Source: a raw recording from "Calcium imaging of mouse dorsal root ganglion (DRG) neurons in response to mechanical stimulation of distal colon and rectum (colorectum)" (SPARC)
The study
The authors stimulate the colorectum mechanically (distension, mucosal shear) and chemically while filming ganglia still connected to it ex vivo, to characterise which sensory neurons respond and where they lie.

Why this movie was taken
It is one of many recordings across mice, spinal levels and stimuli, not chosen for what it shows. It films the L1 DRG of mouse 20200624 (female, 18.2 weeks, saline group). The stimulus, read from the file name, is fluid flow along the colorectal lining (mucosal shear); onset times are not recorded. VGLUT2 sensory neurons express GCaMP6f (brighter when calcium rises); only a small share of a ganglion's neurons serve the colon. Widefield. Top panel: fluorescence, reduced in size. Bottom panel: the same field aligned, showing each spot's rise over its baseline relative to its surroundings (black none, white 4%), lightly smoothed in space and time. It hides field-wide changes; focus shifts, movement or drifting debris can light it up, and rings or crescents are probably dust. 175 frames, about 35 s (timed from this mouse's other recordings), one kept in 12, so brief events can be missed. Scale not recorded.

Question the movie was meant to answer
Do any neurons in this ganglion change their calcium signal during the recording, and if so where, when and for how long?

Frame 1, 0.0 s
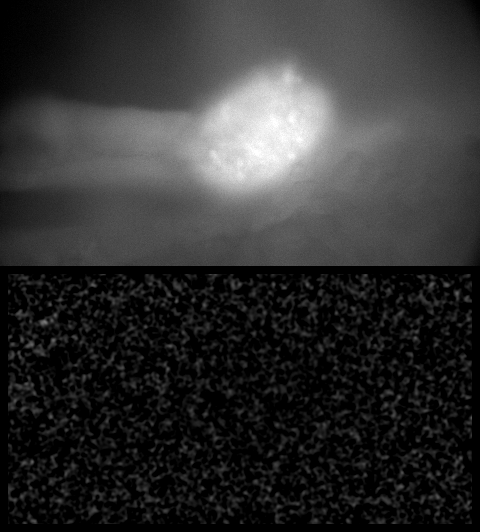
The L1 dorsal root ganglion houses the cell bodies of pseudounipolar sensory neurons, each sending one axon branch out to the periphery and one into the spinal cord. Here the ganglion is the bright oval swelling, packed with VGLUT2 neurons whose resting GCaMP6f fluorescence merges in widefield, with a few somata standing out as brighter spots. The paler bands leaving both ends are probably the root and spinal nerve carrying their axons.

At thoracolumbar levels, colonic afferents generally reach the ganglion through the splanchnic nerves. Flow along the mucosa should deform their endings and open mechanically gated channels; if spikes follow and invade the soma, voltage-gated calcium channels admit calcium and GCaMP6f brightens, then fades over about a second or more as calcium is cleared. Because few L1 neurons serve the colon, any response should be confined to one or a few scattered somata.

At present no neuron shows a calcium rise: the change map holds only fine, faint speckle, present outside the ganglion as well as over it, as expected of camera noise. The brighter somata therefore reflect standing differences in indicator level, resting calcium or depth, not evidence of firing. Whether flow has begun is unknown.

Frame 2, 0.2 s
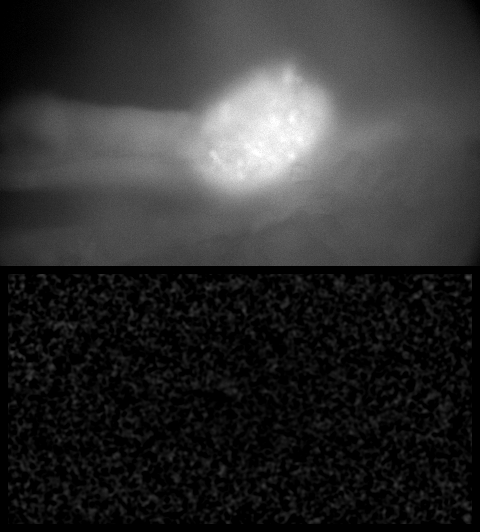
The ganglion's neurons stay quiet across this fifth of a second: no soma shows a calcium rise that stands clear of the noise. The same somata remain the bright ones, and the change map over them is still fine speckle, no stronger than outside the ganglion. The slightly stronger specks over the nerve side at the start have not persisted. GCaMP6f in a soma that had just fired a burst would brighten within roughly a tenth of a second and fade more slowly, so such a cell should still be lit here.

The interval is too short to say whether these neurons are insensitive to shear. Flow may not have started, the few colonic afferents may not yet have reached threshold, or single spikes may admit too little calcium to detect in widefield, where out-of-focus light from neighbouring cells dilutes each soma's signal. For now this serves as a resting reference.

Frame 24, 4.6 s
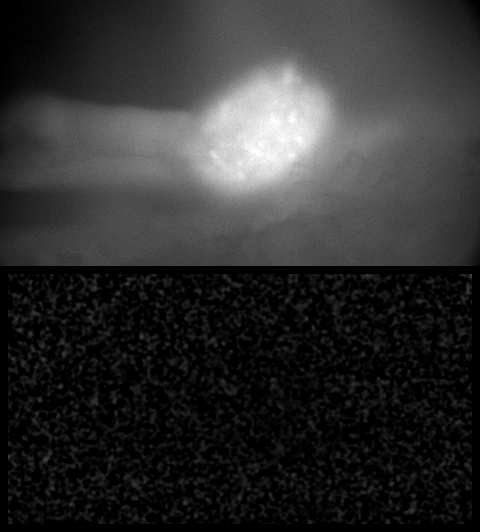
The ganglion's neurons remain essentially at rest through these four seconds: no soma shows a clear, sustained calcium rise. The same bright somata persist, and the change map over the ganglion is flickering speckle, if anything fainter than over the dim surroundings, as expected where more light makes noise proportionally smaller. The one exception is a soma-sized patch of only about 0.5%, inside the ganglion toward the thicker nerve trunk, which shows at about 1.2-2.2 s and then fades. It is too weak to call activity. A rise of even one or two percent in a single soma should have stood out.

This is stronger evidence than the first fifth of a second, because it is long enough for a burst to load a soma with calcium and for GCaMP6f to decay. It argues against sustained or repeated firing strong enough to detect, including spontaneous firing, in the neurons in view. Isolated spikes, or activity in deeper cells, could still be missed. Either flow has not begun, or it has not yet driven these neurons detectably; the movie cannot distinguish these.

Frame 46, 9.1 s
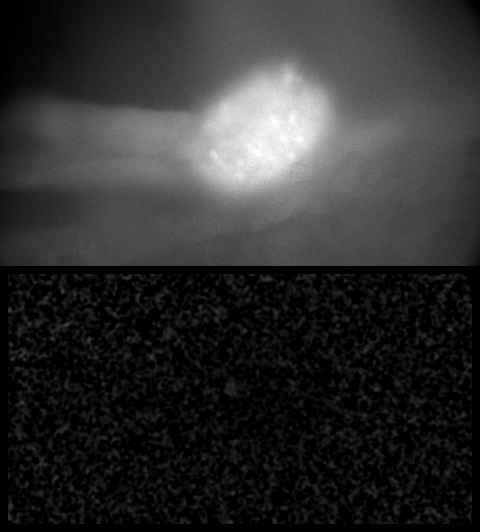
No neuron has switched on; a weak patch inside the ganglion, toward the thicker nerve trunk, keeps wavering in one place while the rest of the ganglion stays at rest. It is about the size of a soma, shows faintly at about 5.8 s and again from 7.6 to 9.1 s, and also appeared at about 1.2-2.2 s. Holding its place while the surrounding speckle reshuffles, and being filled rather than ring-shaped, fits a cell body better than dust.

The rise is only about 0.5%, no larger than at its first appearance, so this is a wavering signal and not the start of a build-up. A deep neuron firing now and then could produce it, diluted by out-of-focus light from its neighbours, but so could slow local tissue movement or debris. It has none of the quick rise and slower fall expected of a clear GCaMP6f transient. Without a flow onset time, shear cannot be assigned as the cause.

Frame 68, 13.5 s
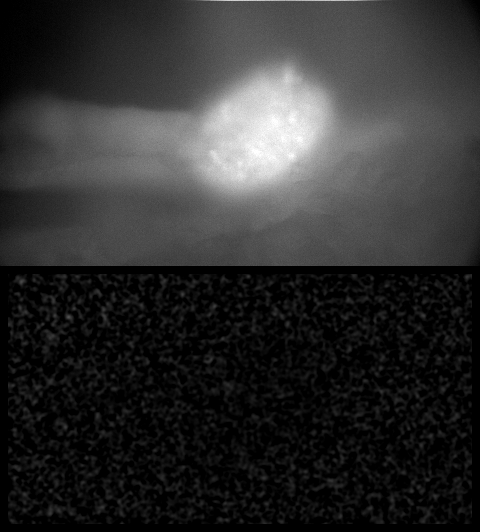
The weak patch toward the thicker nerve trunk still has not become a clear calcium response, and no other soma has joined it. It fades into the speckle after about 9.3 s and returns in the same place from about 12.1 to 13.3 s, again at only about 0.6%, weakening by 13.5 s. Steady firing that outpaced calcium clearance should have held or raised the signal.

The return to one place leaves room for a deep neuron firing in sparse bursts, with calcium pumped out between them, but the signal is too close to the noise to establish that. The standing somata stay equally sharp, and the ganglion as a whole moves too little to reproduce the wavering, so a focus change is a poor explanation; movement confined to that spot remains possible. Most neurons in view remain quiet, as expected if few serve the colon or flow has not begun.

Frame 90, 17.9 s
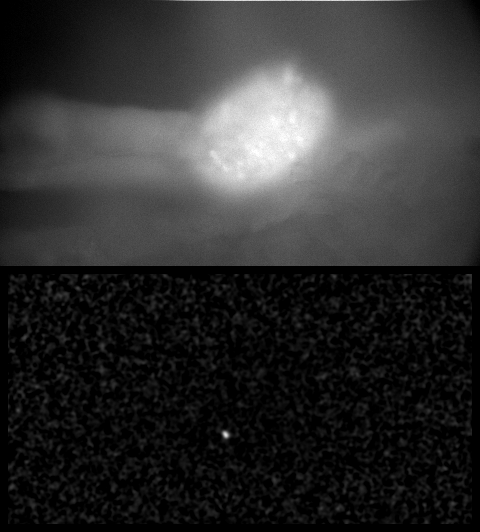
One neuron has switched on: a single soma near the edge of the ganglion, on the side facing the thicker nerve trunk and among the standing bright somata, raises its calcium in two steps. A weak foot of about 0.5-1.5% starts at about 15.3 s, then the signal climbs sharply from 16.3 to 16.7 s. Its compact, filled spot reaches roughly 3.8%, far beyond the speckle, and stays in place through 17.9 s.

The foot probably reflects a few early spikes, and the sharp climb a faster burst, each spike opening voltage-gated calcium channels in the soma. The signal dips at about 17.1 s and is back near its peak by 17.7 s. A single burst should only decay, so more spikes must have arrived. In mouse DRG somata, GCaMP6f usually returns to baseline within 1-2 s, and transients add together when spikes repeat faster than about one every two seconds (PMC6513768), so even modest firing could hold calcium up. A focus shift should have changed neighbouring somata too, and drifting debris would be expected to move.

This is the first convincing response, and it lies well away from the earlier faint patch. One responder among quiet neighbours fits a sparse colonic afferent, but without flow timing, spontaneous firing remains possible.

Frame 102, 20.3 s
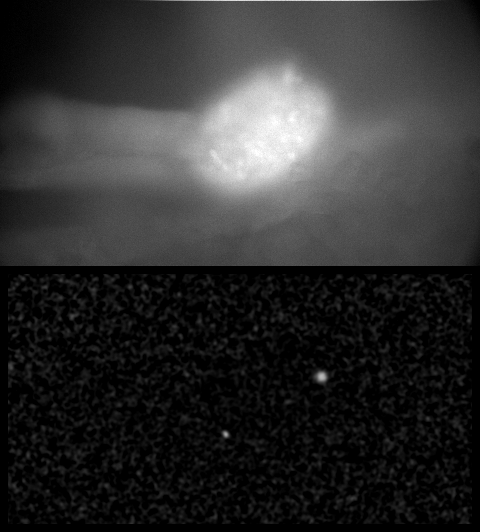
A second neuron has joined the first, at the opposite side of the ganglion near the edge facing the thinner nerve. Its signal starts weakly at about 17.7-17.9 s, climbs steeply from 18.7 s to a little over 3% at 19.5 s, dips to about 2.4% at 20.1 s and is rising again at 20.3 s. This rise takes nearly 2 s, as if successive spikes added calcium progressively. Its spot is about half as wide again as the first cell's, which suggests a larger soma or one lying deeper, out of focus.

The first neuron stays lit, now for about 5 s, but its signal wavers: it sinks to about 2.4% by 18.5 s, recovers to 3% at 18.7-18.9 s, reaches 3.4% at 19.9 s and weakens again. These swings are larger than the noise. They fit separate spikes or short bursts about a second apart, each adding calcium before the last has cleared, better than slow clearance of one burst.

The roughly 2.4 s stagger could reflect different thresholds, or flow reaching separate receptive fields at different times. Two isolated responders among quiet neighbours fit sparse colonic afferents and argue against a focus shift, but unrelated spontaneous firing remains possible.

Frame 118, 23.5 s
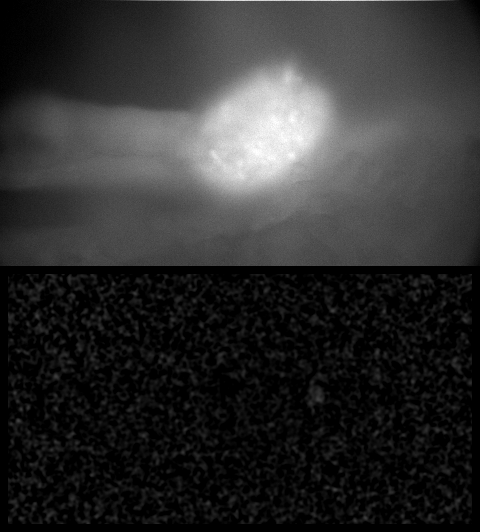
Both responding neurons have gone quiet, one after the other. The first loses most of its signal between 20.1 and 21.1 s, while the second is at its height; a trace of under 1% lingers in the first until about 22.5 s. The second reaches the 4% display limit at about 20.9 and 21.9 s, dips slightly between, then falls from 22.1 s and is lost by 23.5 s. The responses therefore lasted about 6 s each, or nearly 7 s for the first with its tail.

Firing probably stopped or slowed in each cell, letting calcium pumps and intracellular stores clear the soma. The signals halve in roughly 0.6-0.7 s, in line with the 1-2 s return to baseline reported for GCaMP6f in mouse DRG somata (PMC6513768), so the falls look like ordinary clearance after the last spikes. The second cell's dip and recovery suggest a renewed burst. Similar durations with staggered starts and ends would fit a brief stimulus reaching separate receptive fields in turn, but that is a guess without flow timing.

A faint, broad patch of about 0.7% emerges beside the second cell from about 22.7 s and remains at 23.5 s, when that cell has returned to baseline. It was absent when the second cell was brightest, so it is not spilled light from that soma. The standing somata keep their sharpness, so a weakly active, deeper neighbour is more likely than a focus shift.

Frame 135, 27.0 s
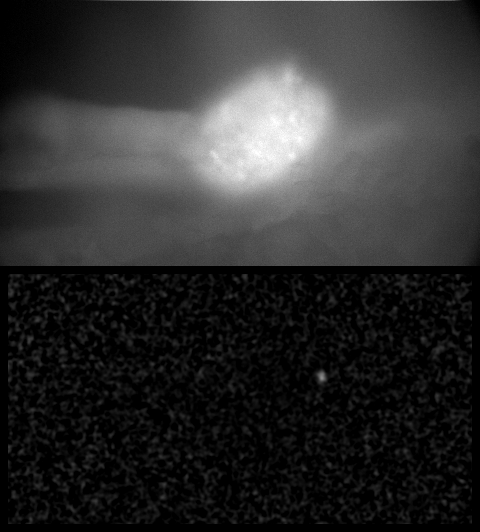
The second responder is firing again: the soma near the ganglion edge facing the thinner nerve raises its calcium for a second time after less than a second at baseline. Its signal jumps back at about 24.3 s, climbs to about 2.5% at 25.9 s, dips to 1.4% at 26.6 s and is rising again, at about 2%, at 27.0 s. The spot lies in the same place and has the same width as in the first episode, so this is almost certainly one cell and not a neighbour. The weaker peak suggests fewer or more widely spaced spikes than before. The dip and recovery point to renewed firing, since a single burst should only decay.

The broad, faint patch beside it persists, strongest at about 23.3-24.1 s and again near 25.7 s, and has nearly gone by 27.0 s while the soma is brightening. The two have different time courses. That fits a weakly active, deeper neuron, although slight local movement is not excluded. The first responder stays quiet, so the ganglion as a whole has not reactivated.

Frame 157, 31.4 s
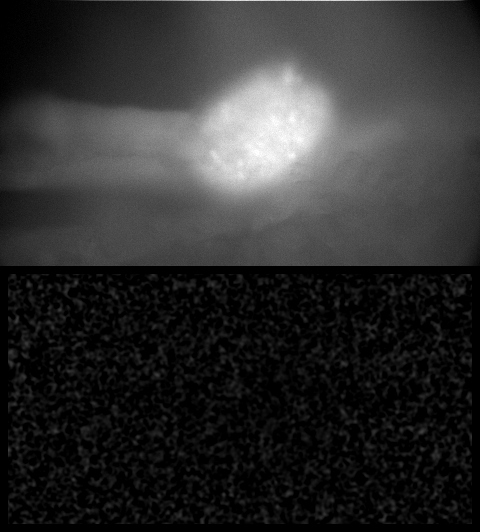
The second responder has returned to baseline again, leaving no soma clearly active. Its signal near the edge facing the thinner nerve holds at about 2.4% until 27.8 s, is down to about 1% at 28.4 s and is lost in the speckle by about 29 s, so this second episode lasted about 4.5 s. Neither the first responder nor the broad patch beside this cell returns. The weak patch seen before the first response, toward the thicker trunk, flickers again, but only at about 0.5%.

The cell loses half its signal in roughly 0.4-0.6 s, although it had stayed raised for over 3 s. With clearance that fast, a single early burst could not have sustained the signal, which supports repeated firing that then stopped or slowed sharply. The standing bright somata remain about as sharp as before, so a focus change is an unlikely cause of this loss.

The firing may have ended because flow stopped, because the ending adapted to continuing shear, or because a spontaneous bout finished; without flow timing these cannot be separated.

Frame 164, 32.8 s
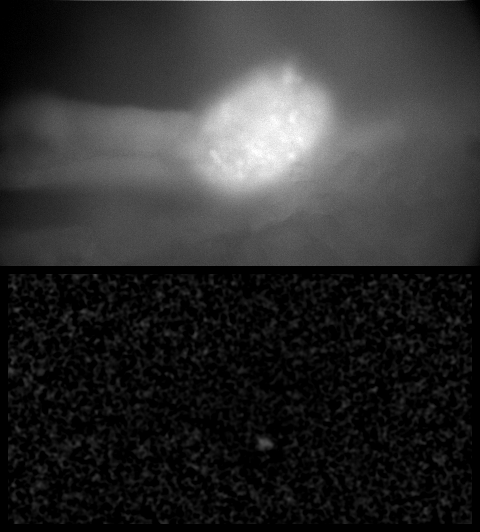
A third neuron, near the ganglion's margin along its long flank between the two nerve ends, is beginning to raise its calcium after more than 3 s of quiet. It is barely hinted at by 32.4 s, emerges faintly at 32.6 s and is a filled, soma-sized patch of roughly 1.3% at 32.8 s. A rise over about 0.4 s fits spikes reaching the soma, with calcium still accumulating, although smoothing blurs the onset.

The signal has held its place only briefly, so this is a probable response whose duration is not yet known. The standing somata are as sharp as before, and one isolated spot favours a single firing cell over a focus shift. It lies well away from both earlier responders, so it is a different cell. Renewed activity after silence could reflect another flow episode or spontaneous firing, and the rest of the ganglion stays quiet.

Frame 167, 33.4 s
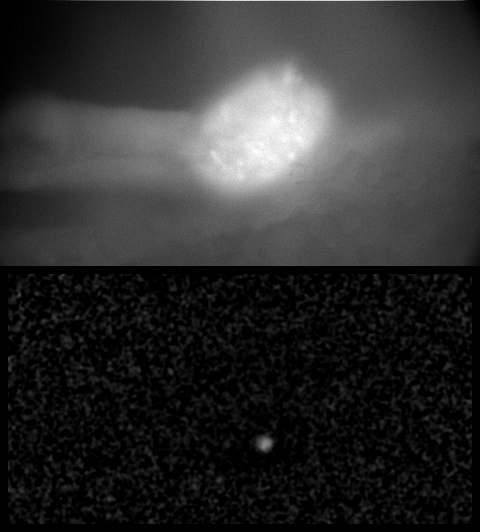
The neuron on the ganglion's long flank is now clearly responding, its calcium still climbing. Its signal grows steadily from about 1.3% at 32.8 s through 33.0 and 33.2 s to roughly 2.2% at 33.4 s, while holding its place and filling out into a rounder, soma-sized spot. This makes firing more convincing than noise or drifting debris. No other soma lights up with it and the standing somata stay recognisable, so a focus shift is also a poor explanation.

The rise has now lasted about 1 s, too long for a single short burst at its start. More probably spikes are still arriving, admitting calcium faster than pumps and stores remove it. Its rise is more gradual than the first responder's sharp climb and closer to the second's, which may reflect a lower firing rate or a deeper soma. Its spot is also the broadest of the three, as a larger or more out-of-focus soma would be. Whether shear drives it remains unknown.

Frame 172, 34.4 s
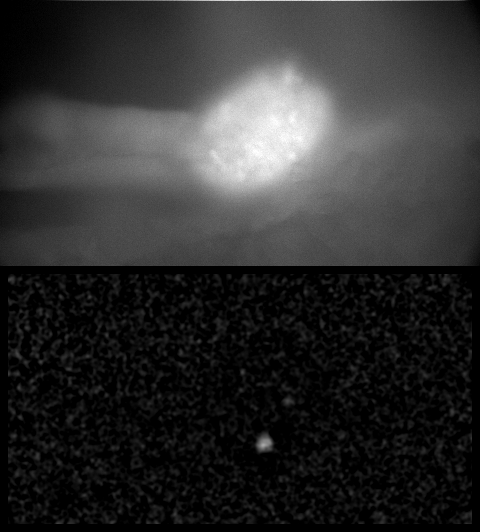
The long-flank neuron is now holding its calcium high. Its soma brightens from about 2.2% at 33.4 s to about 2.6% by 33.8 s and then stays level through 34.4 s, so it has been raised for about 2 s. A rise that levels off suggests that calcium entry from continuing spikes is now nearly matched by pumps and stores. Since the earlier responders lost half their signal in well under a second once they began to fall, a single early burst is an unlikely explanation. Unlike those cells it shows no clear dips, as if its spikes come too close together to separate, or its clearance is slower.

Another cell has joined, weakly. A soma-sized patch of about 1% appears abruptly at 34.2 s, deeper inside the ganglion and toward the thinner nerve, and is already weaker in the fluorescence at 34.4 s. It lies well away from all three earlier responders. A step up followed at once by a fall is the shape expected of one or a few spikes, and a focus shift would be unlikely to pick out one small spot; two time points still make it provisional. The recording is nearly over, so how long either signal lasts may go unseen.

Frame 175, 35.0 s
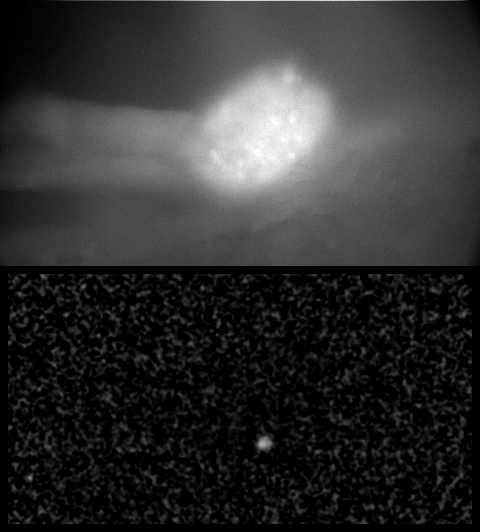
The long-flank neuron is still holding its calcium high when the recording ends. Its soma stays lit at roughly 2.6% from 34.4 to 35.0 s with no clear decline, so the response has lasted at least 2.6 s and its end goes unseen. This prolongs the plateau and favours continuing spikes, with calcium entry balanced by clearance.

The cell deeper in the ganglion fades to about a third of its first height by 34.6 s, and a faint trace lingers at the same place to the end. A sudden rise that decays within about half a second fits a brief calcium transient from one or a few spikes, so it is a probable but minor responder. The coarser speckle at 35.0 s spans the whole field, probably because smoothing has fewer frames to average at the end, and does not indicate wider activation.

Overall, the ganglion shows four seconds-long responses from three somata, one of which responded twice, and a probable brief transient in a fourth, among many quiet neurons. Sparse colonic afferents could produce this, but without flow timing neither shear nor spontaneous firing can be assigned.

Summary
Colonic afferents keep their cell bodies in the DRG. Flow along the mucosa should deform their endings, and spikes reaching the soma would open calcium channels and brighten GCaMP6f until pumps and stores clear the calcium. Here the VGLUT2 neurons showed no convincing rise for about 15 s, apart from a weak patch of about 0.5% that came and went in one place.

A soma facing the thicker nerve trunk then rose weakly from about 15.3 s, sharply at 16.3-16.7 s, and had lost most of its signal by 21.1 s. A second, near the thinner nerve, rose from about 17.8 s, peaked at about 4%, and was lost by 23.5 s. The same soma responded again, more weakly, from 24.3 to about 28.8 s. After more than 3 s of quiet, a third neuron on the long flank rose from about 32.4 s and was still raised, at roughly 2.6%, at the end. A fourth soma deeper in the ganglion probably gave one brief transient at 34.2 s. Repeated dips and recoveries in the first two cells suggest spikes or short bursts about a second apart, although spikes were not recorded. Most neurons in view stayed quiet.

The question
Yes: four convincing calcium responses arose in three neurons. They lay near the thicker trunk (about 15.3-21 s, with a faint tail to 22.5 s), near the thinner nerve (17.8-23.5 s and 24.3-28.8 s, the same cell) and on the long flank (32.4 s to at least 35.0 s). The first three lasted about 4.5-6 s; the last was cut off after at least 2.6 s. A brief transient at 34.2 s, deeper in the ganglion, is probable. The clearest evidence is at 16.5-20.3, 19.3-22.3, 25.5-28.0 and 33.0-35.0 s.

The movie answers where, when and how long clearly for these responses, and focus stayed steady enough not to explain them. It answers only partly for the whole ganglion: deep, weak or very brief activity could be missed. Without flow timing or a no-flow control, it cannot show that shear caused them.

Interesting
1. The first neuron also brightened in this ganglion's other shear recording, at about 16.5-22.5 s, close to its timing here. That hints at a response locked to the stimulus, if both recordings share a flow schedule. Against this, shear recordings from three ganglia of other mice show calcium rises scattered from start to end. Confidence in shear as the cause is moderate at most; repeated, time-stamped flow with no-flow recordings would test it.

2. The first two neurons also responded in a distension recording of the same ganglion and focal layer, while a cell close to the second responded strongly there and stayed silent here. Purely mucosal afferents ignore distension and make up only 1-4% of mouse splanchnic colonic afferents, and muscular-mucosal ones are reported only in the pelvic nerve (PMC6288476). These two cells may therefore be stretch-sensitive afferents that flow also deforms, or spontaneously active cells. Confidence is moderate that the cells match, low about their class. Interleaved graded distension and flow, with receptive-field mapping, would decide.

3. Calcium stayed high for seconds, then halved in roughly 0.4-0.7 s at the end of the first three responses. This fits the 1-2 s recovery reported for GCaMP6f in DRG somata (PMC6513768), so the plateaus probably reflect repeated spikes and not slow clearance. A faint, broad patch beside the second cell, from 22.7 to about 27 s, may be a deeper neighbour with its own time course. Confidence is fairly high for the first point and low for the patch. Full-rate imaging with nerve recordings would resolve the spikes; two-photon imaging would separate the cells.

